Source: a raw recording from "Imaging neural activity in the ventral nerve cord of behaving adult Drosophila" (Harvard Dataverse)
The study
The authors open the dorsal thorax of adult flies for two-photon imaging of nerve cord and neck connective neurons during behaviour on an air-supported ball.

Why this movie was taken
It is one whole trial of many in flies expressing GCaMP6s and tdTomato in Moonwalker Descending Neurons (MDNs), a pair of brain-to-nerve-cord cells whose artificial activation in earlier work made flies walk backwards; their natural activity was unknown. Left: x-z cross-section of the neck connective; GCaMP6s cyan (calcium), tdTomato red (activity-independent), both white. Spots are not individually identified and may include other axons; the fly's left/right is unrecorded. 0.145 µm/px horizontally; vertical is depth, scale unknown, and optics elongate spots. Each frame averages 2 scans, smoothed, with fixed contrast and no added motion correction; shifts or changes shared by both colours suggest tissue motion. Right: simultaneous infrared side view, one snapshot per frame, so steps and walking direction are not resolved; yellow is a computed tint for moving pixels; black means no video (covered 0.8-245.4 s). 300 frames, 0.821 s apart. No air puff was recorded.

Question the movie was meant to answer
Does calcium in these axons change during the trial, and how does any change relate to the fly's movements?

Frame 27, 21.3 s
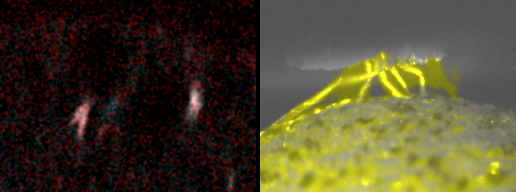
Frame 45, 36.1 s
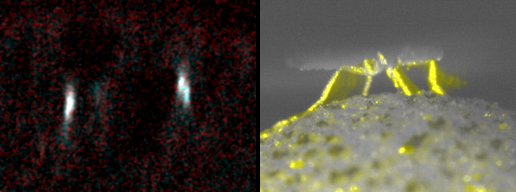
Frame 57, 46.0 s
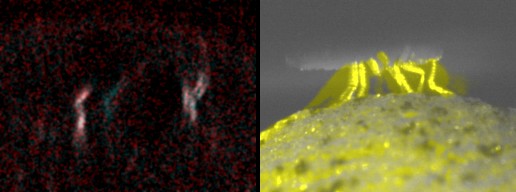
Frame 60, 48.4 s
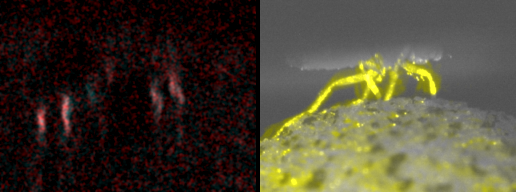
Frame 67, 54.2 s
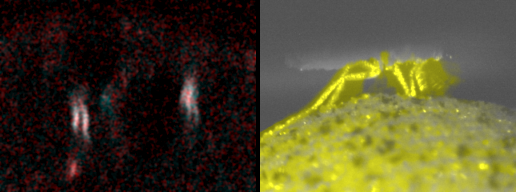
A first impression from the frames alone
Putative MDN calcium rises before the fly stands still and falls during the standstill. Frames: before all three clear standstills GCaMP6s gains on tdTomato on both sides while legs and ball still move. It then falls while the fly stands, even when probable front legs sweep. A steadier connective should brighten both reporters, so it does not explain this order. Established: activating MDNs drives backward walking, and adult MDNs contact Pair1 neurons, whose activation arrests forward walking (PMC8298091). Inference: natural MDN activity may brake walking or drive a few backward steps before arrest. GCaMP6s is slow, so spiking probably began before the visible rise. Three events in one trial is few.

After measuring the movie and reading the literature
Backward-walking neurons light up before many stops
In half of 20 pauses filmed in three flies, nerve cells that can make flies walk backwards became more active in the second or two before the fly halted, probably because many of those pauses ended a small backward movement.

Not testable here: whether moonwalker descending neurons (MDNs) cause stopping, since nothing was silenced and full-rate ball direction is absent. The general claim is also limited: half of the stops lack a clear rise, and most calcium transients end in no standstill.

Artificially activated MDNs make flies walk backwards. The first reader saw their calcium rise before three standstills and fall during them. Two of those three show it cleanly: at 105.9 and 121.5 s the GCaMP6s/tdTomato ratio about doubles on both sides while the ball still moves, then decays after it stops. At 14.0 s the ratio was already high and a brief pause had just occurred.

Across four trials of three flies, 13 of 20 stops have a high ratio one frame beforehand and 10 of 20 a clear rise. This exceeds circularly shifted times, with or without the main movie (p about 0.001), and when fly1 or the puffed fly3 is left out. It weakens for longer stops and for a looser threshold; within movies, the change is significant only in fly1. Air puffs matter in fly3, where 23 of 28 transients lie near a puff, but the fly2 trials had none. The lead is one or two frames, with synchronisation good to about one, so precedence is marginal.

What happens on entering a stop? Slow ball motion can be tracked between snapshots (2 false matches in 480). All 10 trackable high-ratio entries move rightward; of 3 low-ratio entries, 1 moves right and 2 left (p=0.038, chosen after seeing the data). A looser rule gave p=0.10. Because the forelegs are on the right, rightward should mean backward; this is inferred. Rightward motion had higher ratios in three of four movies.

So the likelier account is ordinary: many of these pauses end a small backward movement, during which MDNs are active. The source paper (PMC6197219) reports MDN activity before brief backward walking and cautions that order cannot be established. Alignment to stops is the addition. Braking through Pair1 (PMC8298091) remains possible.

One bout does not fit. In fly1 both profiles stayed about four times their usual ratio for 28 s while the ball was almost motionless, then fell after walking resumed. Left-profile green rose 4.8-fold against 1.1-fold for red, and neighbouring profiles did not rise, so stillness of the tissue is not enough; clipping may flatten the plateau. Three later standstills in that trial were low. It is one bout in one fly. Stop-aligned optic flow from all archived MDN trials would decide.

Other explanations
1. MDN brakes forward walking without backward steps (first reader; Pair1). For: pre-stop rise above chance; high ratio throughout a 28 s standstill. Against: all 10 trackable high-ratio entries move right; most transients have no stop; low-ratio stops exist. About 0.2, and it can coexist with backward movement. The needed test, MDN or Pair1 silencing, cannot be run here.
2. Chance overlap of frequent transients with few stops. For: 3 of 17 coincide in main; the first rise measure in main gave p=0.29 for 5 stops and 0.09 for the long ones; no single movie except fly1 passes the change test. Against: pooled p<=0.001, robust to leaving out either fly. About 0.08.
3. Steadier tissue brightens both reporters. For: red falls with ball motion (r=-0.22 main, -0.61 other4) and correlates with the ratio (0.40 and 0.73). Against: in fly1 left-profile green rose 4.8x and red 1.1x; middle and upper profiles did not rise; later standstills in that trial stayed low. About 0.03.
4. Air puffs drive both calcium and stopping. For: in fly3, 23 of 28 transients lie within -1 to +3 s of a puff, against 31% expected after shifting; its stop at 73.6 s follows the 69.5 s puff. Against: no puffs in either fly2 trial; fly1 puffs come after all but two of its stops; fly3 stops at 49.4 and 57.1 s precede the first puff; the test holds without fly3. About 0.02 overall.
5. Isometric backward effort or bracing. Fits the fly1 plateau; low ratio at 206, 247 and 295 is against stillness alone. Untested.
6. Clock error: sync is within about 1 frame and the lead is 1-2 frames, so precedence is marginal.

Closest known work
Nearest: PMC6197219 (opened by passages). Same flies and data type; natural MDN calcium before brief backward walking. Left as new: alignment to stops, and the sustained signal during one long standstill; neither is described in its text.
PMC8298091 (opened at passages): adult MDN-Pair1 contact; Pair1 activation arrests forward walking. Artificial activation, not natural activity at stops.
PMC6097840 (opened at passages): larval MDNs activate backward and suppress forward crawling. Larva, stimulation.
PMC11446846 (opened at passages): halting neurons FG, BB, BRK; MDN treated as a backward-walk command. No natural MDN activity at stops in passages read.
PMC7710706 (opened at passages): MDN targets for hindleg stance and swing.
PMC13001486 (opened at passages; preprint): MDN synchronous firing needed to start backward walking.
PMC10076225 (opened at passages): ascending neurons, including MANs, encode pushing and backward walking; different cells.
PMC9605690 (opened at passages): descending-neuron populations; fewer active at rest; backward walking too scarce to analyse.

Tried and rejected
Correction to my first version: it listed main 216, other3 35 and the 131 shift as stop-entry motion; they lie inside or after the pause. The strict test uses only the interval ending at the first still frame.

Rejected: MDN as a general stop signal (most transients have no nearby standstill; 10 of 20 stops lack a clear rise). Fall during every standstill (fly1). Tissue steadiness as sole cause.

Mixed or negative: ball dip around transients, p=0.04 and 0.025 in the two fly2 trials, p=0.50 and 0.74 in fly3 and fly1. High ratio predicting a stop of at least 2 frames within 3 frames: main 0.111 vs 0.005, other4 0.135 vs 0.032, other2 0.044 vs 0.021, reversed in other3 (0.020 vs 0.035). Fall rate during standstill at high ratio is not consistently faster than in walking: main -0.22 vs -0.07 log2/s, other2 -0.53 vs -0.17, other3 -0.04 vs -0.12, other4 -0.03 vs -0.09.

Processing limits: frames average 2 scans, 0.82-0.97 s apart, so rise order is at the limit. Ratio uses the 350 brightest pixels of summed colours, so tissue motion can add noise. Clipping makes peaks lower bounds. Three movies were chosen by the archive excerpt, not at random. Full-speed ball tracking failed and was excluded.

